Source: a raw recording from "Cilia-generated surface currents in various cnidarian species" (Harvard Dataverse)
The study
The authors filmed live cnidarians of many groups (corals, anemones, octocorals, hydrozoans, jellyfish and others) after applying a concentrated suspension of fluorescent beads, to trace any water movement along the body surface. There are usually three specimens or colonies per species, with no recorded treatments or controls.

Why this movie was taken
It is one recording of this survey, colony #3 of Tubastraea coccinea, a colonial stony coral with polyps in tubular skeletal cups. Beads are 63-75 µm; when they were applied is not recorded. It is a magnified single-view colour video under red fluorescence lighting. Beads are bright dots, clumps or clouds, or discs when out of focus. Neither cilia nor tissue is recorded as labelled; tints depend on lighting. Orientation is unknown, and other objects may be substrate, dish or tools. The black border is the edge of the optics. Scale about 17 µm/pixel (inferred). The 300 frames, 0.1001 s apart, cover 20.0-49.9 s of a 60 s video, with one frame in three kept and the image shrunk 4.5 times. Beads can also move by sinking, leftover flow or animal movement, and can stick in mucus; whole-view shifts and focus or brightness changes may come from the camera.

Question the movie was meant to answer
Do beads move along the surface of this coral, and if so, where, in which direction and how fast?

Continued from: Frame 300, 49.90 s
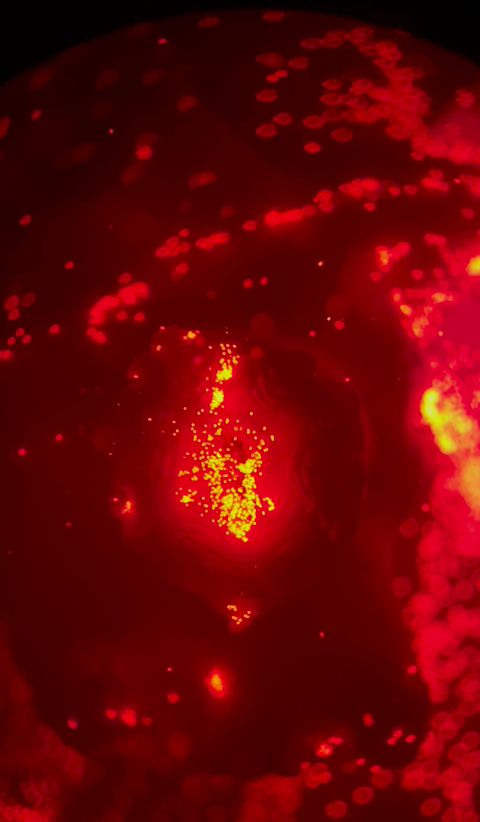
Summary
A *Tubastraea* polyp feeds on plankton, so water and mucus moving over its epidermis could affect capture, cleaning and gas exchange. At 20.0 s, beads covered the polyp's central region and part of its rim and lay widely around it. By 25.8 s the rim had largely cleared. Some beads had drawn into the central patch at about 0.1-0.2 mm/s, while others had left over the far rim or streamed off the flank opposite the bare lobe at about 0.35 mm/s. Beads outside the bare lobe ran along its margin to neighbouring tissue at 0.3-0.4 mm/s, until that route ran short of beads at about 37 s.

Beyond the far rim, a bead sheet travelled outward, tore open (29.6 s) and narrowed into a lane moving at roughly 0.4-0.5 mm/s, with sharply focused beads returning against it at 0.2-0.4 mm/s. The central patch looked steady but was not still. Around a dark slit, probably the mouth, beads spread outward at about 0.06-0.11 mm/s throughout, and many turned back within a millimetre. The area the patch covered shrank by about 40% between 25 and 48 s. No swallowing was seen.

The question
Largely answered for movement, not for its driver. Beads clearly move close to this colony along repeatable paths: inward over the outer oral face (mainly 20-29 s), outward from the mouth slit to about half a millimetre (to the end), off the opposite flank, along the bare lobe's margin to the neighbour, and between polyp and neighbour in opposing lanes. Fixed clumps beside moving beads exclude whole-view motion. Speeds rest on the inferred scale and ignore movement in depth.

Persistent lanes favour cilia. A second recording in the survey, catalogued as another colony but apparently showing this polyp in the same view, repeats the outward flank stream, margin route and lane with a different bead load; this suggests the colony's shape or surface sets them. No cilia are resolved, however, and a broader drift of about 1-3 mm/s persists. Many defocused beads may travel above the surface rather than along it.

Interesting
1. Opposing lanes link the polyp and its neighbour, and some beads appear to turn between them. Neighbours might share or reprocess water, slowing renewal or giving particles a second chance of capture. I am confident of the counterflow, less so of a closed eddy or ciliary drive. Test with three-dimensional tracking in still water, before and after reversibly arresting cilia, with a bare skeleton as control.

2. Some bead groups, including the polyp's upper streak and lower tail and the lane's tail clump, stay almost fixed while nearby beads pass. They may be mucus traps or sheltered water; either is plausible. Test by labelling mucus, or by gently removing it and re-adding beads.

3. Bead paths begin at the mouth slit about ten times as often as they end there. This could be upwelling where eddies meet over the mouth, or water and rejected beads leaving the mouth; in black corals, flow rises to the mouth and spreads sideways, and particles are sometimes ejected [PMC13319206]. I am confident of the outward spread, not of its source. In the second recording, beads first move inward nearly to the slit, so the direction may vary. Test by side-on imaging of the mouth, comparing food-coated with plain beads, and checking the gut for beads.

